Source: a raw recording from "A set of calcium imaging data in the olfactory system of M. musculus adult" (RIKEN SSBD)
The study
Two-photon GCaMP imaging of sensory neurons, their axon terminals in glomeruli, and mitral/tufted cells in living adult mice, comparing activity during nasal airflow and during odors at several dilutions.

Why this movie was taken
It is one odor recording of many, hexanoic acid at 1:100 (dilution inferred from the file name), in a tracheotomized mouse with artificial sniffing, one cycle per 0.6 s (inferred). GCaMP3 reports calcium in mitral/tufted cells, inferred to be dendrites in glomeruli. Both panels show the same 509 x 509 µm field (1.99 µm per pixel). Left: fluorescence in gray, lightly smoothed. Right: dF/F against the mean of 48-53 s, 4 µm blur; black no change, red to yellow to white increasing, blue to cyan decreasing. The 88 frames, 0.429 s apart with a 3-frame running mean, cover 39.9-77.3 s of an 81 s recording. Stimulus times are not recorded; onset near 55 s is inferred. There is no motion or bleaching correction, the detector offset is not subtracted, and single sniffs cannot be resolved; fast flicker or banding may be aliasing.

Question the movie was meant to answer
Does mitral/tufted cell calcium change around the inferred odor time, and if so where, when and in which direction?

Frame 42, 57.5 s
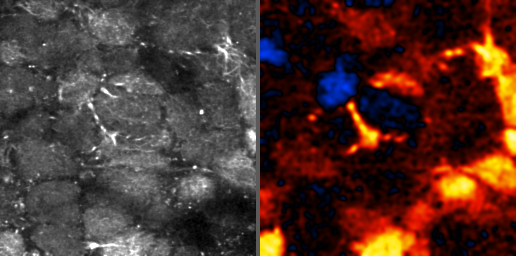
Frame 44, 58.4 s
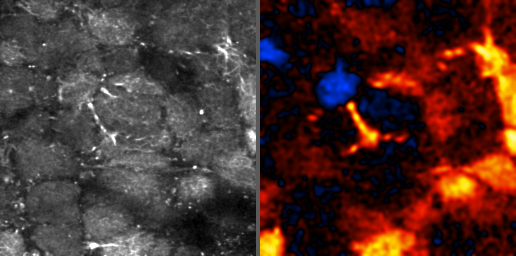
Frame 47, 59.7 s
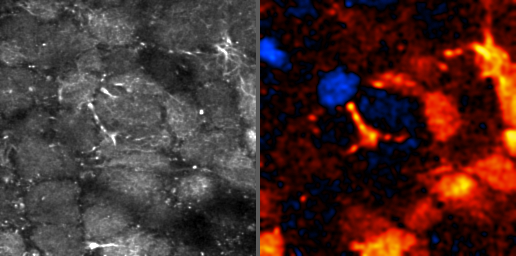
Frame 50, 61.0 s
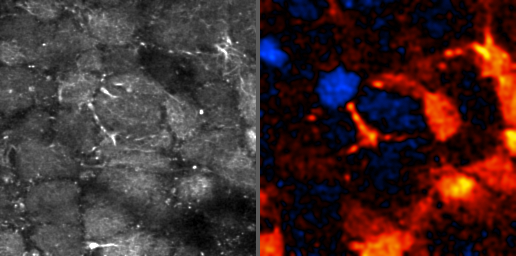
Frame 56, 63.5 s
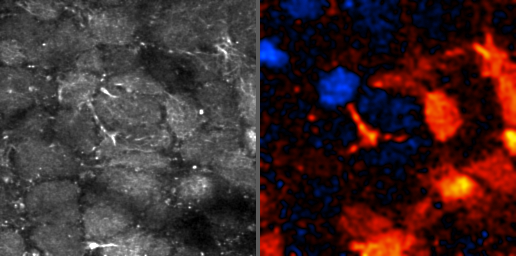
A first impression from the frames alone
One glomerulus seems to run on a delayed clock: dead time, non-adapting plateau, slow fall after the others collapse. Seen: its tuft stays near reference while others jump at 55.4-56.2 s. It lifts at 57.5-58.4 s, fills its territory to a sharp border, and hardly declines through 67.8-68.3 s while early responders lose their signal. It then fades over several seconds, to about 74.7 s. It also lit alone and weakly near 47.2 s, so it is a separate unit. Established: GCaMP3 kinetics are shared across these cells, and most early responders fall within about a second, so the indicator alone cannot explain the lag. Inference: a slowly arriving and slowly leaving ligand would shift both edges the same way. Hexanoic acid could be sorbed in mucus or reach a recessed epithelial zone late, or an impurity or mucosal product could be the ligand. Release from inhibition explains the late start more easily than the late end.

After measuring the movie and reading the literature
One smell-map unit answers late, stops late
In what appears to be one mouse smelling hexanoic acid, one glomerulus (a cluster of nerve endings in the smell centre) turned on about three seconds after a fast neighbour and off three to four seconds after it, in 3 of 3 trials, for a reason these movies cannot identify.

The cause cannot be tested here: there is no sensory-axon movie, no blank air, and no change of odor duration or dilution. What follows concerns one glomerulus in three trials of one field.

A glomerulus is where sensory axons carrying one receptor meet the dendrites that relay their signal. The fast glomeruli here rise within about a second near 55 s and fall within about a second near 67.6 s. One does not. It is flat when its neighbours jump, reaches half height at 58.5 s, holds a plateau, and falls to half only at 71.7 s. Half-rise lags are 2.8-2.9 s and half-fall lags 3.2-4.1 s in 3 of 3 trials. The territory was drawn from the sister trials and then applied to the main movie. Drift is a quarter pixel at most, no pixel is clipped, and the tuft switches as a whole within one or two frames. The running mean can smear an edge by only about 0.43 s. The early glow equals that of the ring. The lone lift at 47 s occurs in 1 of 3 trials.

It is the only coherent late riser in the averaged map, but not the only late ender: a bright spot, a patch to its upper right and two weaker areas also stay up after the odor in 3 of 3 trials.

The first reader proposed a ligand that arrives and leaves slowly, shifting both edges alike. Equal shifts fit less well, because the off delay is longer. A single pool with a 5 s time constant and a steep threshold fits best and predicts one trial from another best (error 0.040). Two results limit it. A free description with separate delays nearly ties (0.043), and ordinary receptor saturation fails (0.073), so steepness of 5-7 must be added, which a bulb circuit could supply. Release from inhibition also remains open: one suppressed glomerulus recovers at once, but others recover slowly or are suppressed only after the odor. I put slow sensory drive at 45% and a circuit cause at 40%.

The nearest paper opened reports slow rises, with hexanoic acid as the example, and prolonged returns in glutamate onto the same dendrites. Other work shows slow and persistent glomeruli and assigns most drive to sensory input. Nasal metabolites delay responses by only 50-200 ms. What may be new is the dead time, plateau and late fall together. The record has no paper text, and the source paper, which may plot this trace, was not found.

I judge the timing real and repeatable, the mechanism undecided. Imaging this glomerulus's sensory axons across odor durations and dilutions would decide; a pool with threshold predicts that stronger odor shortens the start lag and lengthens the end lag.

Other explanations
1. Slow bulb circuit (intraglomerular excitation that builds and outlasts input, or waning inhibition), about 40%. FOR: the needed steepness; a slight dip in trial 1 at 55-57 s; other sites with activity outlasting the odor in 3 of 3 trials; suppressed areas nearby. AGAINST: no dip in trials 2 and 3; blocking multisynaptic excitation is reported to alter slow dynamics modestly, mainly reducing adaptation (PMC8578712). My earlier argument that suppressed neighbours all recover within about a second was too broad: the strongest one is within 0.04 of baseline at 69-70 s in 3 of 3 trials, but a second stays at -0.12 to -0.13 in 3 of 3, the central tuft is still at -0.05 to -0.06 in 2 of 3, and the area below it becomes suppressed only after the odor (-0.12 to -0.13, 3 of 3). Release from inhibition is therefore not excluded for either edge.
2. Odor line or impurity with its own slow rise and wash-out, about 12%. A general delivery lag is excluded by the fast glomeruli in the same trials; a slow second compound is not.
3. Indicator kinetics or calcium buffering alone: under 3%. Neighbours with the same indicator fall in about 1 s, and slow clearance makes no dead time.
4. Motion, focus, bleaching, saturation or display: under 2%. The 3-frame mean smears an edge by at most about 0.43 s to each side, against lags of 2.8-4.1 s. No projection or excerpting is involved in the traces; the averaged map was checked against each trial.
5. Chance: under 1%, given 3 of 3 trials.

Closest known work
PMC8059884 (Moran 2021, opened) is nearest: glutamate imaging on mitral/tufted tufts shows 'prolonged increases that returned slowly to baseline after odorant offset, and slow, facilitating rises (e.g., hexanoic acid)', robust over repeats. Same: odor, compartment, slow rise, slow return, repeatability. Left as new, within the passages I read: one unit with a flat dead time, plateau and late fall over about 12 s of odor, with the off lag longer than the on lag.
PMC6397951 (opened): wide-field GCaMP6f shows prolonged glomeruli and slow-rising ones peaking long after a 2 s stimulus; mixed cell types.
PMC8578712 (opened): direct sensory input provides most of the drive and its dynamics.
PMC13684750 (opened, a check, preprint): nasal metabolites delay responses by about 50-200 ms; four identified acid-sensitive glomeruli answered acids in about 75-100 ms. The lag here is at least 14 times longer, which speaks against a simple metabolite account.
PMC6768483 (opened): rise times vary by bulb region and odor. PMC7073388 (opened): paired glomeruli have similar latency and decay. PMC6826284 (not opened, abstract): tests of chromatographic deposition. PMC6674558 (Spors 2006) is not in the open collection.

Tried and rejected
Weaker in 3 of 3 trials: two- and three-stage low-pass, common delay plus low-pass, pool with n = 1 or n = 2; separate rise and fall constants without delay. Not rejected: separate delays with separate rise and fall times. The trial 3 model comparison in checks mixed an automatic and a hand-set offset time, so a check replaces it. Rejected: spread within the tuft slower than one or two frames, clipping, drift, a weak prompt response (ring matches). The 47 s event is 1 of 3. Spors 2006 could not be opened.

